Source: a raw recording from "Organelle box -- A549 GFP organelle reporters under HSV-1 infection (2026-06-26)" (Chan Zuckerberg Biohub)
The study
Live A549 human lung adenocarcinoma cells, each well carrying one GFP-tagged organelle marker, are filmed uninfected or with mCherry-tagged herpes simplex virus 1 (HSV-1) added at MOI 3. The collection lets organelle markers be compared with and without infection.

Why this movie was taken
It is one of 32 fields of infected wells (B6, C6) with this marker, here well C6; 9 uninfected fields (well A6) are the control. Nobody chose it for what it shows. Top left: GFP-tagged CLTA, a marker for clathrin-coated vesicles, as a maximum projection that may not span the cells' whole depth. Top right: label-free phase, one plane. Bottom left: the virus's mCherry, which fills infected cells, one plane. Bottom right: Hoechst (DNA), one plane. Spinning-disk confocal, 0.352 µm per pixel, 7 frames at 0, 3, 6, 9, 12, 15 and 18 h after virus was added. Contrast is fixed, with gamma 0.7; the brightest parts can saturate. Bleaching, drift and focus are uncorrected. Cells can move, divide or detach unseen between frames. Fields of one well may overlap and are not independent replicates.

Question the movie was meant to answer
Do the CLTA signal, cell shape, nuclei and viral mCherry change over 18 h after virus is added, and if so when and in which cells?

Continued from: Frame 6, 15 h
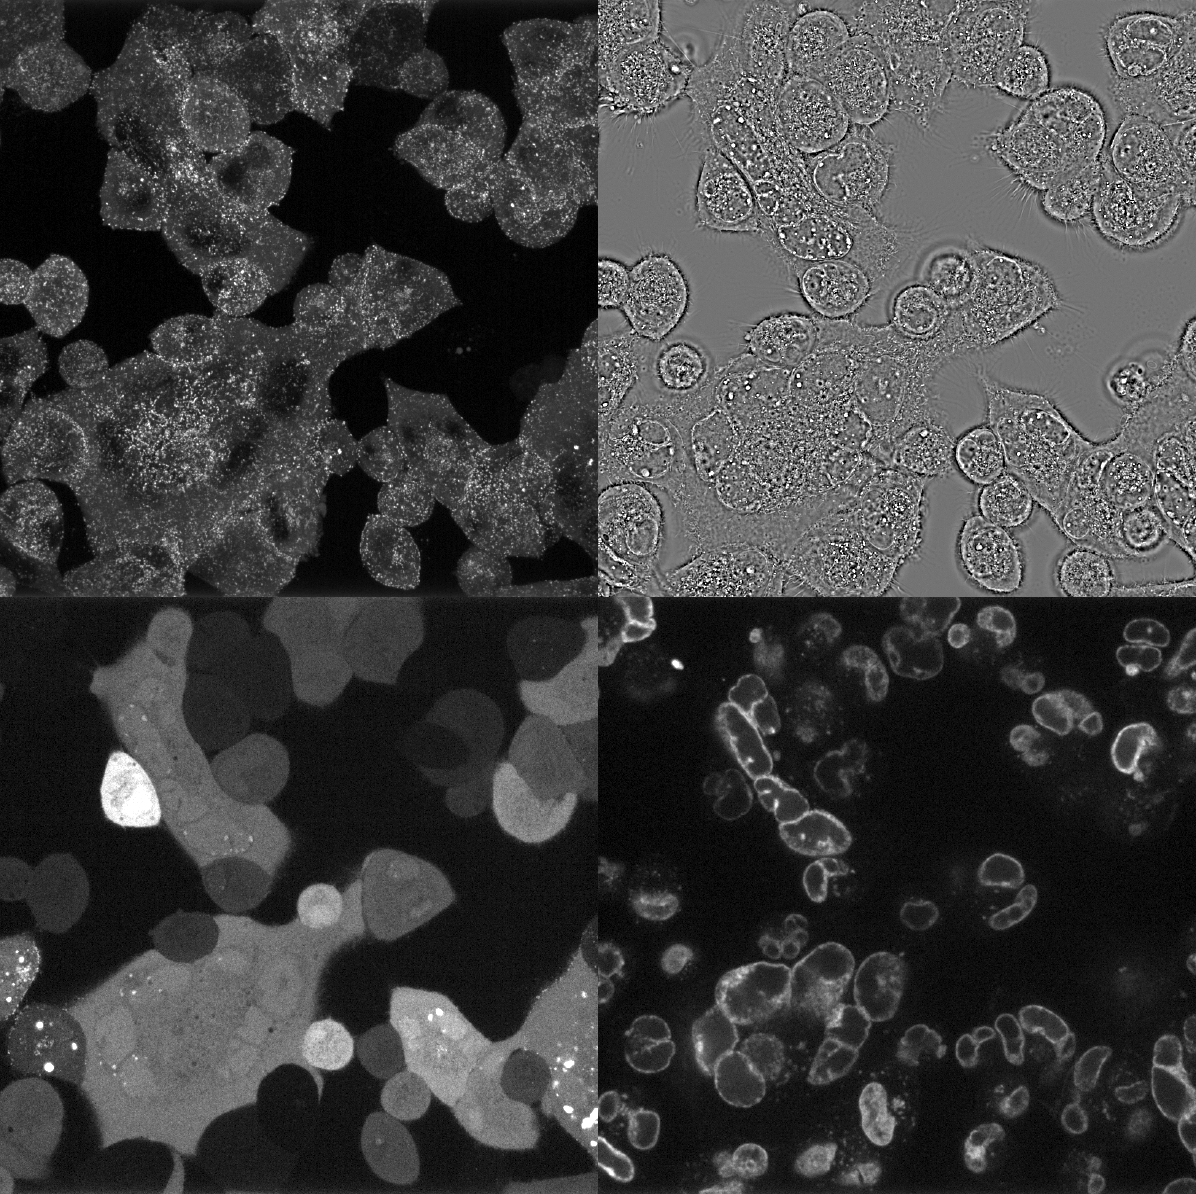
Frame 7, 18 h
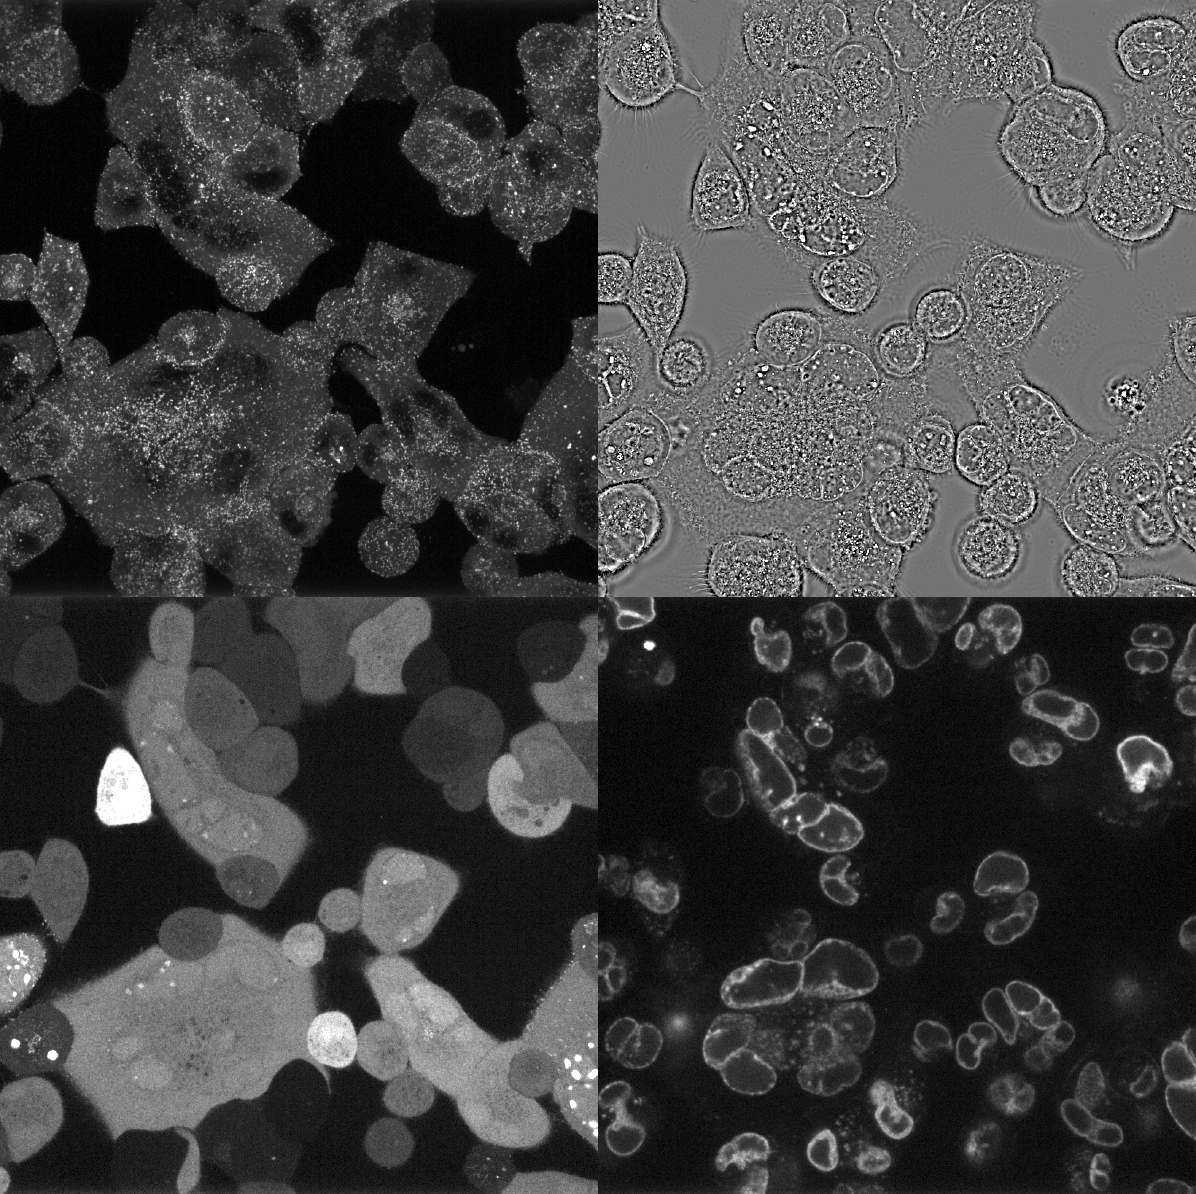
The infected syncytium is pulling in its margin while viral protein keeps accumulating. The giant cell has withdrawn the arm that reached the dimmer angular cell, leaving only small rounded cells between them. That neighbour kept its sharp boundary and has brightened separately, so it was infected but had not fused. The near-saturated cell likewise stays distinct beside the curved syncytium: strong expression and proximity do not guarantee fusion.

In the angular cell nuclear mCherry has strengthened to about 1.3 times the cytoplasmic level, and its lower neighbour keeps the excess it had at 12 h, probably because tagged viral protein collects in nuclei. Nearly all sharply focused nuclei are hollow, and two of the giant cell's are very large, as expected from growing replication compartments. Even the two dimmest cells below the giant cell, whose chromatin was filled at 15 h, now show rimmed nuclei.

Clathrin puncta persist in the giant cell's centre, now looser, among small mCherry-excluding vacuoles or droplets, so coats scatter without obvious loss.

One rounded, mCherry-positive cell has respread into a spindle, so rounding can reverse. Few cells look dead. Open space has held near 28% since 12 h, whereas uninfected fields are now almost closed, with filled nuclei and dividing cells, so infection probably drives the earlier retraction; their sparser start keeps this short of proof.

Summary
Clathrin cycles between the cytosol and coats on the plasma membrane, endosomes and trans-Golgi. HSV-1 replicates its DNA in the nucleus and, in other work, takes its final envelope from trans-Golgi or endosomal membranes (PMC3066548, PMC8262985), so infection could disturb this system.

At 0 h the cells formed a nearly confluent sheet with juxtanuclear clathrin clusters, no detectable mCherry and many irregular nuclei. By 3 h margins had sharpened, and by 6 h cells were rounding while three cells were clearly, and several barely, mCherry-positive. At 9 h at least 15 cells were positive, hollow and multinucleate profiles appeared, the sheet opened and the giant cell's clathrin had spread into a coarse central field. From 12 to 18 h mCherry rose and Hoechst became confined to rims in most nuclei, probably around growing replication compartments, while gaps held near 28% of the field. The giant cell gathered about eight nuclei by 15 h, probably through fusion, and withdrew an arm by 18 h. Few cells looked dead.

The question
With three uninfected fields for comparison, the answer is clear for mCherry and nuclei and partial for shape and CLTA. Viral mCherry is absent at 0 and 3 h, appears in a few cells at 6 h, fills about two-fifths of the cell area at 9 h and most cells by 18 h; uninfected fields stay dark. Nuclei hollow out from 9 h, including in dim cells, and the last filled nuclei beside the giant cell were becoming rimmed by 18 h; uninfected nuclei stay filled throughout. Open space rises from almost none to 16% at 9 h and 28% at 12 h, and two other infected fields do the same, while uninfected fields close from 29 to 47% to about 1% and keep dividing. Infection therefore probably drives the retraction, although the uninfected well began sparser and rounding starts before most cells show mCherry. CLTA stays punctate. Its scattering is clearest in the giant cell from 9 h, and uninfected cells keep compact clusters, but a measure of clustering fell only late here and not in the other infected fields. CLTA brightness within cells fell by about a sixth, with no fall in uninfected fields; cell thickness and projection confound both.

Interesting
1. Fusion looks selective. The giant cell lost its boundary with one neighbour by 15 h, yet other touching cells, bright and dim, kept sharp boundaries through 18 h. Fusion competence may depend on surface glycoproteins or adhesion. I am moderately sure; overlap could mimic fusion. Mix differently labelled cells, image every few minutes and block viral glycoproteins.

2. The giant cell's nuclei ring a central clathrin field, which by 18 h holds mCherry-excluding vacuoles or droplets. Merged cells may pool their trans-Golgi and endosomes, which in other work gather beside the nucleus and then fragment late in HSV-1 infection, with loss of the centrosome (PMC7948757). The arrangement is clear, its identity a guess. Stain TGN46, endosomes, gamma-tubulin and lipid, then depolymerise microtubules.

3. mCherry does not only fill cells. Puncta appear from 9 h and grow large in some cells, and nuclei exceed the cytoplasm in a right-edge cell at 9 h, the giant cell's lower right neighbour from 12 h and the angular cell from 15 h. These could be assembly sites, aggregates or lysosomes, and nuclear viral protein. I am sure of the patterns, not their meaning. Identify the tagged protein and co-stain for capsid, ICP8 and LAMP1.

